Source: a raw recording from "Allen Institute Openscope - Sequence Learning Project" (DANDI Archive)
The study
Head-fixed mice on a running wheel passively watch three 2 s greyscale natural movie clips (A, B, C) while a multi-plane two-photon microscope images visual cortex. It asks whether cortical neurons come to predict a learned sequence, and whether this is common to several areas.

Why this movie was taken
One of many recordings across areas, depths and sessions; this excerpt was not chosen for its content. Awake male mouse 703100 (136 days, Cux2-CreERT2;Camk2a-tTA;Ai93), anteromedial visual cortex (AM), 262 µm deep, 64 min into a training session, in the random-order block after 500 A-B-C repeats. GCaMP6f in upper-layer excitatory neurons brightens when a cell fires. Left: fluorescence, fixed contrast. Right: dF/F against each pixel's median in this clip, 0% black to +126% white; flickering speckle is noise. 161 frames over 59.58 s, about 0.37 s apart, each averaging 4 raw frames; cropped, shrunk, smoothed, motion-corrected by the authors; no bleaching correction. Pixel 1.17 µm. Onsets (s): A 0.8, 2.8, 10.8, 16.8, 18.8, 22.8, 40.8, 56.8; B 12.8, 20.8, 24.8, 30.8, 42.8, 46.8, 48.8, 52.8; C 8.8, 14.8, 26.8, 34.8, 36.8, 38.8, 44.8; grey screen -1.2, 4.8, 6.8, 28.8, 32.8, 50.8, 54.8, 58.8. Running 13-26 cm/s (3 s means).

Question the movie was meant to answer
Which cells, if any, change in fluorescence, when, and is there any consistent relation to the clips, grey screen or running?

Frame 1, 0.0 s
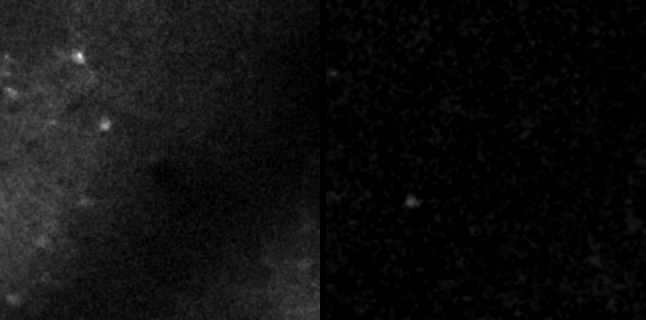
This is a small patch of layer 2/3 in area AM, a higher visual area that in other mouse work receives input from primary visual cortex and is influenced by locomotion. The labelled cells are excitatory neurons: when one fires, calcium enters through voltage-gated channels and binds GCaMP6f, which brightens within tens to hundreds of milliseconds and dims over roughly a second or less, so a brief burst should span only a few of these frames. The clips now come in random order after 500 A-B-C repeats, so a cell driven by an image should follow that clip whatever precedes it, whereas a cell shaped by the sequence might care about order. Running could add a separate, slower influence.

The mouse is running and has faced grey for 1.2 s, and the population is nearly silent. One dim soma in the left part of the tissue is modestly above its median, so it has probably fired recently without a clip on screen; a fainter rise sits at the left edge. The two brightest somata show no such rise, so their brightness is their usual level in this clip, perhaps from high indicator expression or resting calcium. The dark band across the tissue is probably a blood vessel's shadow, which would hide activity there.

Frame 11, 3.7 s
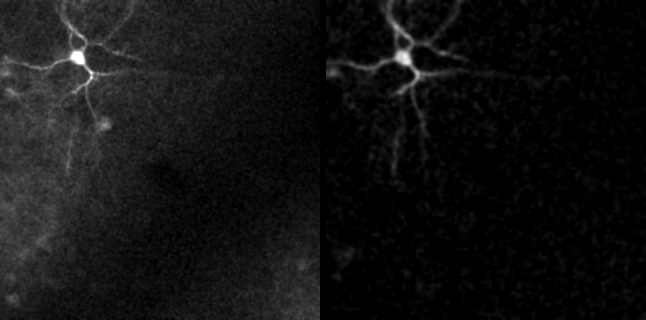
One layer 2/3 neuron, the brighter of the two prominent somata, has just fired strongly, probably a burst. It was at baseline at 3.4 s, yet by 3.7 s its soma is near the top of the dF/F scale and its dendrites stand out far across the tissue. Somatic spikes probably travelled back into the dendrites and opened calcium channels there, although local dendritic spikes could contribute; this sampling cannot show which part rose first. A small spot at the left edge, just below one of its dendrites, rose with it to about 37% and is probably a separate soma. The second bright soma stayed flat, so neither a focus shift nor a population-wide running signal explains the event.

The burst falls within 0.9 s of the second A onset, but the same cell stayed quiet at 1.1 s into the first A. So A alone does not reliably drive it; chance, order or internal state remain possible. Elsewhere, the soma active during grey had nearly returned to baseline by 0.7 s, and two cells at the left rose weakly and briefly near 1.9 s, consistent with sparse firing.

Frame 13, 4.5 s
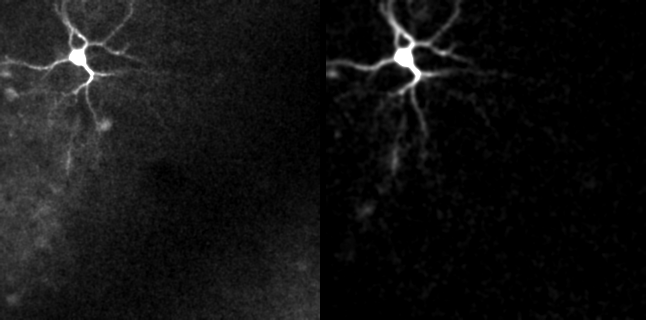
The same neuron has kept firing rather than giving one brief burst: its soma was still climbing at 3.7 s, passed the top of the dF/F scale by 4.1 s and stays there at 4.5 s, along with the base of a main dendrite. GCaMP6f should have begun to dim by now after a single short burst, so more spikes probably kept adding calcium, although the saturated scale hides whether the soma is still rising.

The thin dendrites support this. Most of them hold or are still rising between 4.1 and 4.5 s, and only the faintest far tips dip. Thin branches have more membrane per volume and tend to clear calcium quickly, so their persistence points to continued entry. Along one distal branch below the soma a broader patch is brightening as well; it could be local input, or another neuron's soma lying partly out of focus.

The spot at the left edge, probably a second soma, also holds at about 40%, and another faint spot rises farther below. The second bright soma remains flat, so the activity is still mainly one cell's, now late in clip A.

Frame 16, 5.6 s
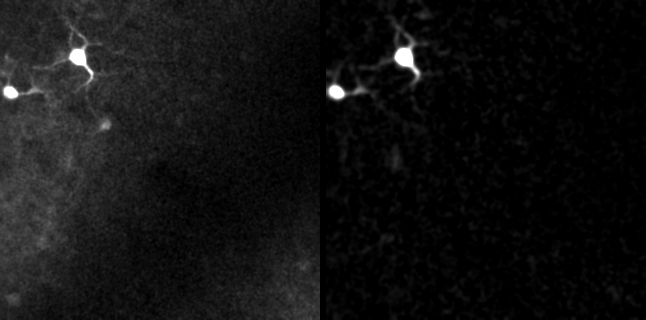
A second layer 2/3 neuron, at the left edge of the tissue, has begun firing while the first cell's response ends. Its soma was near baseline at 4.5 s, bright by 4.8 s, roughly level at 5.2 s, and brighter again at 5.6 s, when a dendrite and its branch point also stand out. That second step suggests further spikes rather than the decay of one burst. The start falls at the change from clip A to grey, so an offset response is possible, but the averaged frames cannot separate a late-A spike from one after the change, and one event could be chance.

The first neuron's dendrites held at 4.8 s, weakened by 5.2 s and have largely faded by 5.6 s, so its firing has probably stopped or slowed near the end of A. Its soma and thick trunk stay bright, as expected from slower calcium clearance there, though saturation hides any somatic decline. The distal patch peaked at 4.8 s and is fading too. At about 13 by 24 µm it is much wider than a thin dendrite, so it is probably another neuron's soma overlapping the branch.

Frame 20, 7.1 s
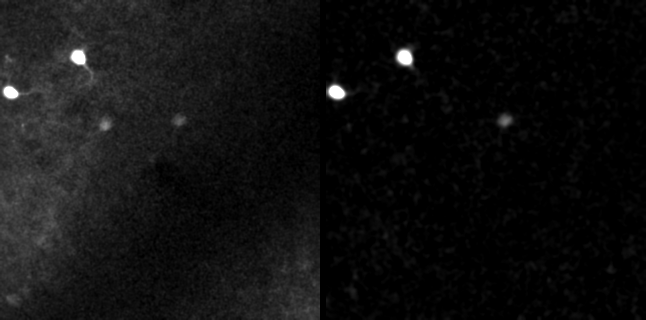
The left-edge neuron fired again, probably, well into grey: its dendrite dimmed at 6.0 s, then brightened farther along its length at 6.3 s, held at 6.7 s and had nearly gone by 7.1 s. A reversal after dimming needs new calcium entry, so this cell's activity outlasts a simple response to the end of A.

A third neuron, across the tissue to the right, joined at 6.3 s with a thin dendrite showing. By 7.1 s that dendrite had faded while the soma was slightly brighter, perhaps because somatic calcium accumulates and clears more slowly, or because a few more spikes followed. It began 1.5 s into grey, before the 6.8 s grey onset, so no screen change explains it; spontaneous activity or internal state is likelier.

The first neuron's trunk has now dimmed too and its saturated soma has shrunk slightly, consistent with calcium clearing after a large load rather than continued strong firing. The neighbouring soma stays flat, so activity remains sparse and unsynchronised during running.

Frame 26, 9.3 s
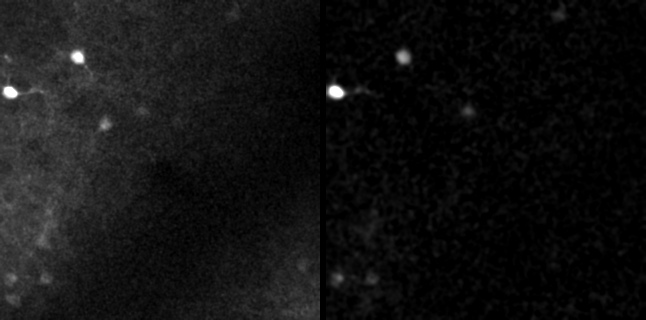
Several neurons have become active together for the first time, about 0.5 s after clip C began at 8.8 s. The left-edge neuron had been dimming, its soma off the top of the scale by 8.9 s, yet at 9.3 s the soma is saturated again and its dendrite stands out, so it has fired anew. A cell beyond the flat second soma and two in the lower left also rise, with faint diffuse brightening of the neuropil on that side. This timing suits visual drive from C, but one presentation cannot exclude running or state. A focus shift is unlikely to explain it all, since neither the first neuron nor the second soma brightens.

Through the preceding grey, calcium was mostly clearing: the first neuron's soma fell from about 8 s, and the third neuron was near baseline by 8.6 s. A cell at the top right rose clearly by 8.6 s, before C, and is now fading, so that activity was not triggered by C.

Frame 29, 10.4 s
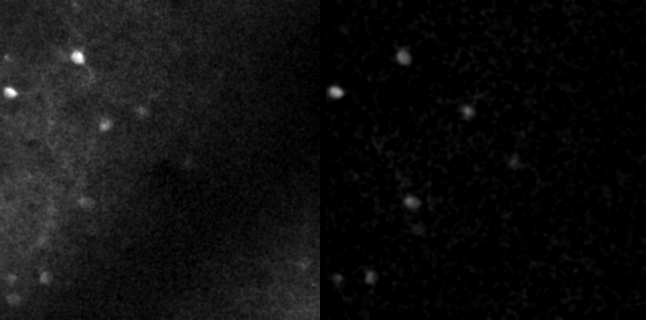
Different layer 2/3 neurons are now firing at different moments within clip C, rather than all answering its onset. The lower-left pair rose together, and the cell nearer the blood-vessel shadow peaked at 9.7 s, about 0.9 s into C, and has faded since, as after one short burst; its ring shape then fits GCaMP6f being excluded from the nucleus. The cell beyond the second soma also peaked at 9.7 s, at about 50%. A neuron in the middle of the left tissue was at baseline at 10.1 s and is clearly active by 10.4 s, with a fainter one near the shadow. Staggering like this could follow the clip's changing content, but spontaneous firing would look the same until C repeats.

The left-edge neuron's dendrite faded by 9.7 s and its soma then dimmed, so its renewed burst was brief. The first neuron's soma still dims only slowly, and its fall is smooth, with no renewed dendritic signal. That fits slow calcium clearance from a very large load, perhaps with strong buffering by abundant indicator in this bright cell, better than a run of extra spikes.

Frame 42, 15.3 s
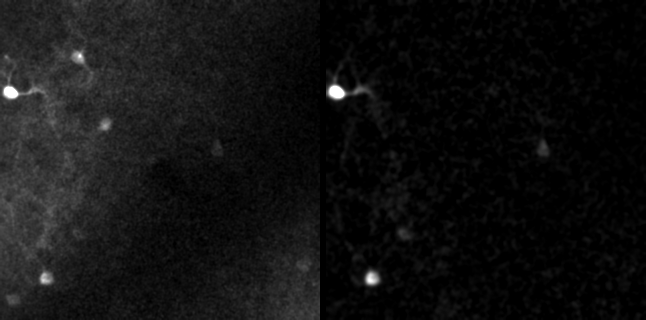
The left-edge neuron has fired strongly at a second clip C, the first sign of a repeatable stimulus relation. It was at baseline at 14.5 s, already near saturation with its dendrite lit at 14.9 s, the first frame after C's onset, and by 15.3 s several dendrites stand out. At the first C it rose about 0.5 s after onset, so the delay is not fixed, and spikes at the very end of B cannot be excluded here. The first C followed grey and this one followed B, its trained predecessor. This neuron also fired around the end of A and into grey, so it is not exclusive to C. The cell beyond the second soma is not repeating.

During the A from 10.8 s, others fired in turn: a neuron high in the middle at 11.2 s, one left of the second soma to about 105% at 11.9 s, the mid-left neuron again at 12.3 s, and the right-hand neuron last seen in grey, which peaked at 12.7-13.0 s across the A-to-B change. The lower-left neuron nearer the shadow jumped early in B, at 13.4 s, and is brighter now. The first neuron only decayed, nearing baseline by 14.5 s, so its burst accompanied just one of three A clips.

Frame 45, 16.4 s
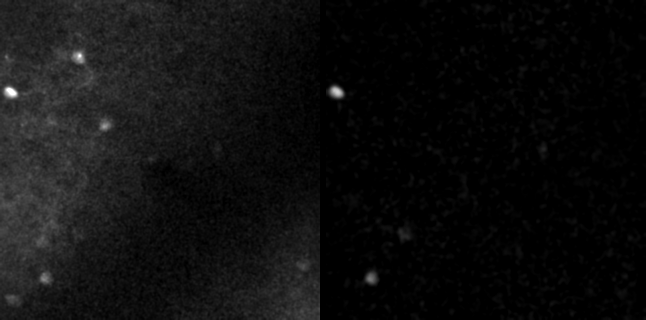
The population is now recovering from its early response to C, and no soma has newly switched on by 16.4 s. The left-edge neuron's dendrites had almost cleared by 15.6 s, while its soma stayed near saturation until 16.0 s and fell below the top of the scale only by 16.4 s. Its burst was therefore probably brief and confined to early C, as at the first C, with the soma clearing its larger calcium load more slowly.

The strong lower-left neuron dims alongside it. This is the pair's member nearer the vessel shadow, which also peaked early in the first C, so it has now risen in both, though here it had started during B; its partner stayed silent. A separate, fainter cell between it and the mid-left neuron peaked at 15.6 s, and one in the shadowed tissue at 15.3 s, neither seen in the first C. The mid-left neuron that fired 1.6 s into the first C is silent at that point now, so the staggered pattern repeats only in part. A lower-right cell rose briefly at 15.6 s. Firing thus fades while C is still on screen and the mouse still running.

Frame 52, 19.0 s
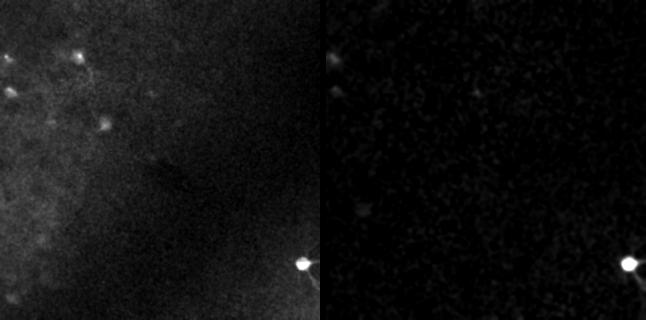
Activity in layer 2/3 passes between separate cells during repeated A clips. A neuron at the tissue's left edge, above the one that followed C, was quiet at 17.1 s, active by 17.9 s (1.1 s into A), peaked at 18.2 s and had nearly faded by 19.0 s. A thin process below it brightened alongside, probably its dendrite, as the C-responsive soma was still dimming.

The lower-right neuron has now fired strongly: weakly up at 17.1 s and quiet again by 18.2 s, it rises at 18.6 s and is saturated with bright proximal dendrites at 19.0 s. Its renewed firing started before the second A at 18.8 s, so that onset cannot have begun it, though it could have added spikes to the final jump.

The first neuron stayed flat through the A from 16.8 s, which followed C. Its burst at 3.7 s came 0.9 s into an A that followed another A; that context now recurs, making about 19.7 s a useful test.

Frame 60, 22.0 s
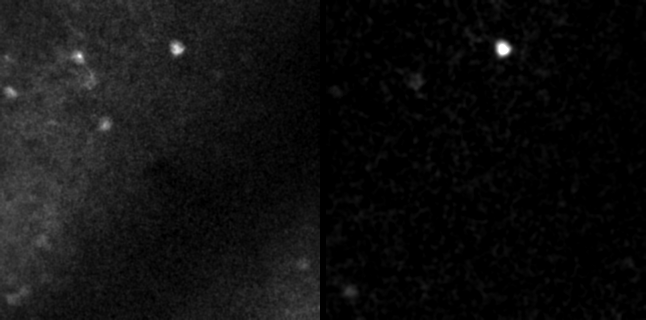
The A-after-A test fails for the first neuron: its soma stayed flat from 19.4 to 20.9 s, so neither A nor that order reliably reproduces its burst. The left-edge cell that followed both Cs fired strongly instead, weakly up at 19.4 s, 0.6 s into A, saturated with its dendrite standing out at 19.7 s, and already dimming by 20.1 s. It is therefore clearly not exclusive to C. The other lower-left cell, silent at the second C, also rose in this A, to about 64% at 19.4 s.

The lower-right neuron held its burst to 19.7 s, then fell almost to baseline by 20.9 s. Its clearance is several times faster than the first neuron's smooth decline, so the cells probably differ in calcium handling or indicator level as well as in firing.

During B, the neuron high in the middle of the tissue switched on: silent at 20.9 s, bright at 21.6 s, saturated by 22.0 s, so spikes probably continued. It had also fired more weakly in the A from 10.8 s, so B is not its only trigger. A dim soma beside the first neuron's trunk and one at the lower left rise faintly alongside; about 25.6 s, in the next B, offers a test.

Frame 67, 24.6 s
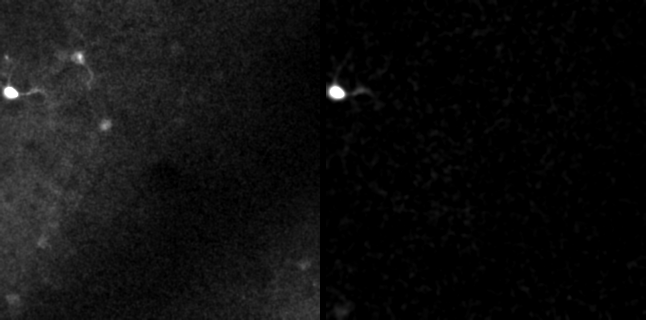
The left-edge neuron has fired two more strong bursts without C, after one in the previous A, so a simple C preference now looks weak. It was quiet at 22.3 s and already up, with a dendrite showing, at 22.7 s, around the change from B to A. Frame averaging leaves it unclear whether spikes began late in B or just after A's onset. Its soma saturated at 23.1 s, then dimmed and lost its dendritic signal by 23.8 s. At 24.2 s its dendrites reappeared, and by 24.6 s its soma is saturated again. Passive clearance cannot reverse like this, so it fired anew, about 1.4 s into A. Fluctuating excitability or network drive probably contributes.

The upper-middle neuron stayed near saturation to 22.3 s, then neared baseline by 23.8 s, so its firing probably stopped late in B. The lower-right neuron rose weakly from 23.5 s and faded by 24.6 s. The first neuron remains flat during this A after B.

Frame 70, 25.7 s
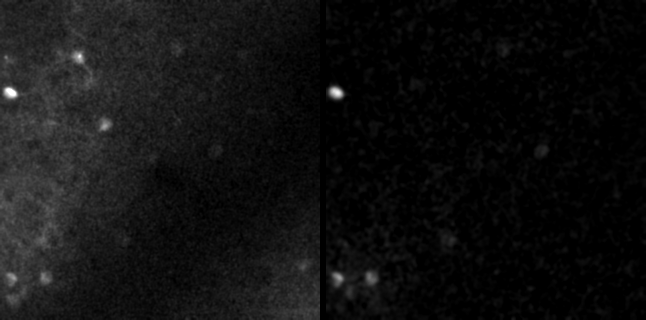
Two lower-left neurons have switched on together early in clip B, suggesting a shared input, while the left-edge neuron recovers. At most faintly up at 25.3 s, both somata are clear by 25.7 s, 0.9 s after onset, with weak diffuse brightening around them that probably reflects nearby dendrites and axons. The steady second soma argues against a large focus shift. This is the same pair that rose together early in the first C, although each has also fired without the other. The one nearer the vessel shadow has now risen early in two Cs and two Bs, so its timing is not specific to one clip; a general response after a clip change, or chance, could fit.

A cell in the shadowed tissue to the right rose at 25.3 s and was already weaker by 25.7 s. The upper-middle neuron's B test gives only a faint rise, so its earlier strong burst has not been reproduced so far.

The left-edge neuron's dendritic signal largely cleared by 24.9 s, and its soma is dimming by 25.7 s, so its second burst probably ended around the A-to-B change.

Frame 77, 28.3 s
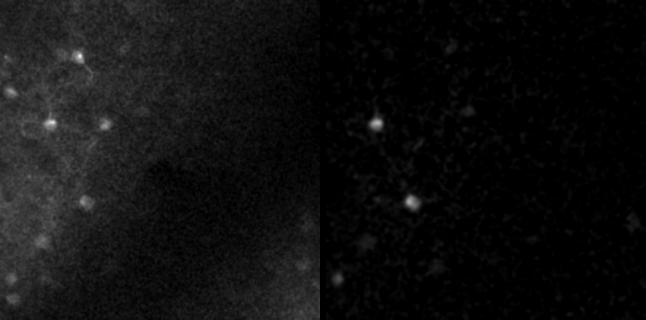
The left-edge neuron did not fire to this third C, so its early-C response is not reliable even in the trained B-then-C order. Its soma only dimmed from 25.7 s, through C's onset at 26.8 s, and is near baseline by 28.3 s. The lower-left pair now separates: the cell nearer the vessel shadow stays low, while its partner rose again to about 42% at 27.9 s. B ended without a strong upper-middle burst, so that test fails, but the dim soma beside the first neuron's trunk rose faintly at 26.4 s, late in B, as it did late in the previous B.

Several other neurons fired in sequence during C. One between the first and upper-middle neurons rose at 27.6 s, 0.8 s after onset. The neuron to the left of the flat second soma, last active in an A, was weakly up at 27.6 s, near the top of the scale at 27.9 s, and is now dimming with thin processes still visible, as after a short burst. The mid-left neuron jumped between 27.9 and 28.3 s, 1.5 s into C, close to its 1.6 s in the first C. It failed at the second C and has fired in A, so late-C drive and chance both remain possible.

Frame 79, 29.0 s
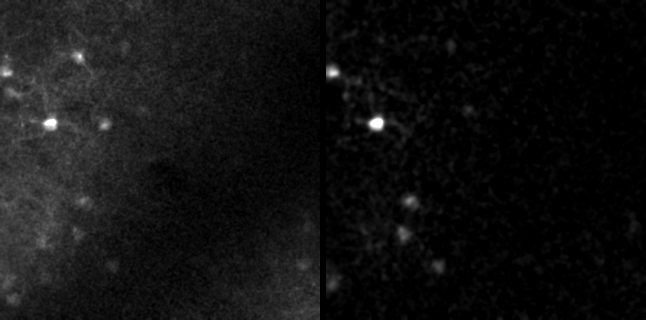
The neuron beside the flat second soma has fired again, so its dimming at 28.3 s was a pause rather than the end of a single short burst. Its soma was brighter by 28.7 s and saturated by 29.0 s, with thin processes faintly visible on both sides; this reversal needs new calcium entry. The rise probably began in late C, before grey at 28.8 s, so the clip change is unlikely to have started it, though it could have added spikes. The cell beyond the second soma, active in the first C, also peaked in late C, at about 33% by 28.7 s.

A left-edge cell went from 19% at 28.7 s to 93% at 29.0 s. It lies about 17 µm from the one that fired in the A at 17.9 s, so it is a different neuron, probably the spot that rose beside the first neuron's burst. Its weak start precedes grey, so late-C drive or an offset response is possible. The tissue did not measurably shift, which favours real firing.

Below, the mid-left cell is fading steadily, while two neighbours rose weakly from about 28.7 s. Firing is thus still staggered across the C-to-grey change.

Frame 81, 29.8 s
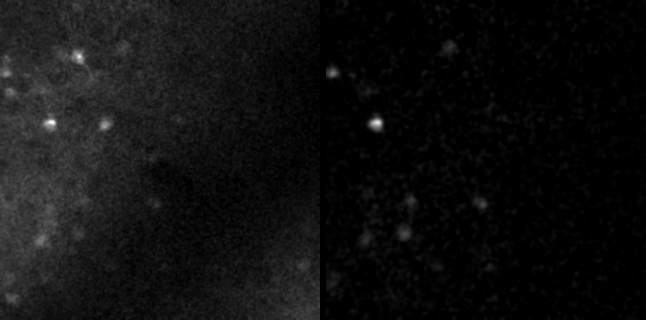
Calcium is now mostly clearing from the neurons that fired around the C-to-grey change, so grey has not sustained their activity. The neuron beside the flat second soma lost its thin processes by 29.4 s and its soma fell below the top of the scale by 29.8 s, so its second bout probably ended around grey onset. The left-edge cell that jumped at 29.0 s dims steadily too. That smooth fall fits calcium clearing after a brief burst, and gives no sign of offset firing that continues into grey.

Lower down, the mid-left cell is fading toward a low level; of its two late neighbours, one fades while the other dims slowly. Meanwhile, a cell at the edge of the vessel shadow rose faintly at 29.4 s and more clearly by 29.8 s, about 1 s into grey. A soma high in the middle of the tissue, the one that rose early in C, is weakly up again, as is one at the lower left. This low, staggered activity without a clip fits spontaneous firing or internal state, though delayed offset responses remain possible.

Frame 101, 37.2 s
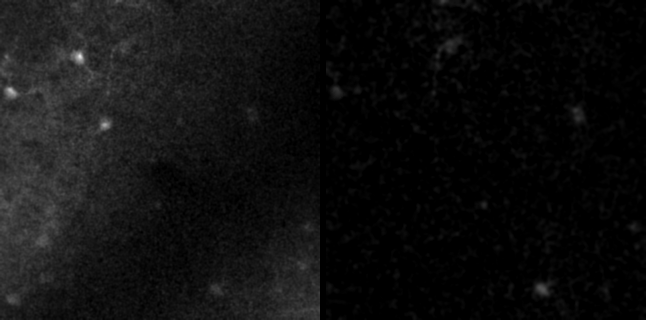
Grey has not silenced this patch: different layer 2/3 neurons keep firing in turn. The neuron beside the flat second soma had nearly cleared by 30.9 s, supporting an end to its firing near grey onset. The right-hand neuron, the one that fired 1.5 s into grey at 6.3 s, rose at 30.2 s and again at 34.6 s, 1.4 and 1.8 s into grey, so this timing has now recurred. It also fired 1.5 s into A at 12.3 s, so grey itself may not be the cause; slow state changes, anticipation or chance are possible.

The left-edge cell that jumped at 29.0 s fired again from 33.1 s, just after B gave way to grey, and stayed high to 35 s, which strengthens an offset response. A different soma below the left-edge neuron had flashed at 32.0 s, in B. Two further cells then fired strongly: one in the lower-left tissue from 34.6 s, before C, and one at the right edge at 35.7 s, 0.9 s into C.

The left-edge neuron that fired at earlier Cs was silent in this C and rose only to 19% at 37.2 s, early in the next. Beaded processes from a neuron at the upper edge brightened near then, and a lower-right cell is clearly up too.

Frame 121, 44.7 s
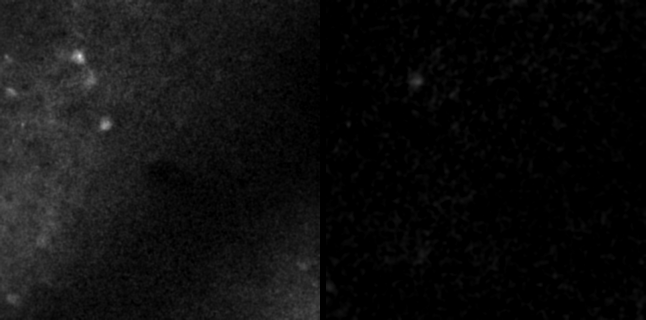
Activity continued through the repeated C clips and then nearly stopped in the A and B that followed, although the mouse was still running, so running alone does not keep these cells firing. A neuron between the first and upper-middle neurons is the clearest follower: it rose to about 55% at 37.6 s, 0.8 s into the second C, and to 37% at 39.8 s in the third, as it had at 27.6 s in an earlier C. It did rise once in grey, so it is not perfectly selective. The left-edge neuron rose at 39.1 s, peaked at 39.5 s (0.7 s into C) and neared baseline by 41.7 s. This supports some C drive, but an unreliable one: other Cs failed, and its bursts during A remain. The right-edge neuron that fired at 35.7 s did so again at 39.5 s, perhaps through shared input.

The A and B, now in trained order, show almost no somatic activity beyond a faint soma in the left tissue at 42.8 s and processes from the upper edge, so familiar order does not visibly boost firing. Then, from 44.3 s, late in B, the dim soma beside the first neuron's trunk rises. It did the same late in two earlier Bs and not in C, which suggests late-B drive.

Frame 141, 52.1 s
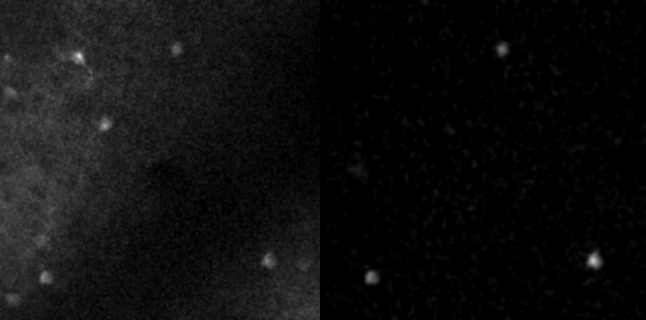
The lower-left neuron nearer the vessel shadow keeps re-firing, with no single clip explaining it. It rose 1 s into C, was at the top of the scale at 46.2-46.5 s with its processes faintly lit, and only decayed through the first B. It fired again by 49.5 s, 0.7 s into the second B, and once more at 51.4 s, 0.6 s into grey. Each return needs new calcium entry. Its bouts begin mostly within about 1 s of a screen change, so a general response to changes, or fluctuating excitability, fits better than a link to B. Its partner rose in late C and again early in the first B.

The cell beyond the second soma rose about 0.6 s into C, to about 49%, as in the first C; all its clear responses so far fall in C. A neuron in the shadowed tissue was active in both C and the second B. The dim soma beside the first neuron's trunk rose again late in the second B, at 50.6 s. The left-edge neuron shows no rise in C, despite trained A-B-C order.

At 51.4 s a lower-right neuron and the upper-middle neuron of 22.0 s switched on together with the lower-left one, so B is not required for the upper-middle cell.

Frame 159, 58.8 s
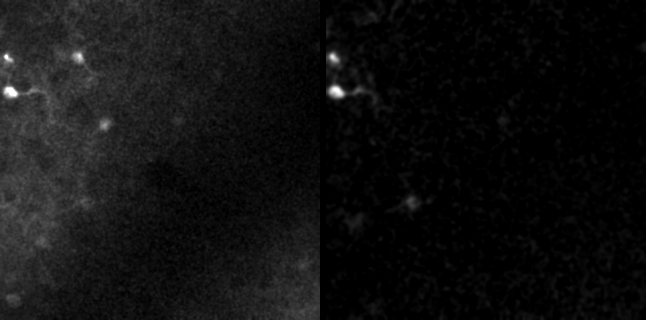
Two neighbouring left-edge neurons have fired strongly as clip A gives way to grey, after an interval of scattered activity. Both were quiet 0.9 s into A, yet by 58.5 s, before grey, the upper one is at about 85% and the lower one is rising, and at 58.8 s the lower cell's soma is near the top of the scale and its dendrite stands out. The spikes therefore began in late A, rather than as a pure offset response. The two bright somata stay flat and the tissue did not measurably shift, so focus does not explain it.

The lower cell's burst at 4.8 s came at the same A-to-grey change, so late-A drive gains support and its proposed C preference weakens. The upper cell is the one that fired in A at 17.9 s, not the neighbour that followed two grey changes. Its only two clear bouts both fall in A, though six other As left it quiet.

The lower-left neuron was only fading in B, then fired strongly in grey by 55.5 s, 0.7 s after the change. A right-edge neuron rose late in B, and the right-hand neuron rose at 57.0 s, just after grey ended. Overall, cells fire sparsely, with mostly loose stimulus timing and no population-wide running signal.

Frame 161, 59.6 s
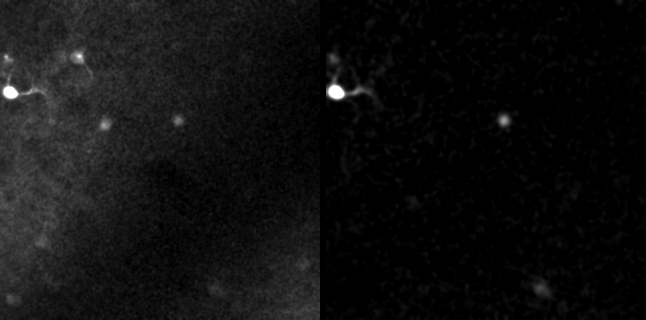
The lower left-edge neuron has fired again in grey, repeating its earlier course across a change from A to grey. Its soma held roughly level to 59.2 s while the dendrite dimmed; by 59.6 s the soma is well saturated, the dendrite has brightened and a second process stands out, which needs new calcium entry. At 4.8 to 5.6 s it showed the same two steps at similar delays, and these are the clip's only two A-to-grey changes. Late-A drive followed by an offset or rebound component fits, though two trials and its bursts elsewhere keep chance open.

Its upper neighbour only dims, so any input they shared did not keep both firing. A neuron right of the flat second soma jumped by 59.2 s and holds, probably the cell active in grey around 30.9 and 34.6 s, but much sooner after onset now, weakening a fixed delay. A lower-right cell also rises while a lower-left one clears. Activity thus stays cell-specific, without a sign that running drives the whole patch.

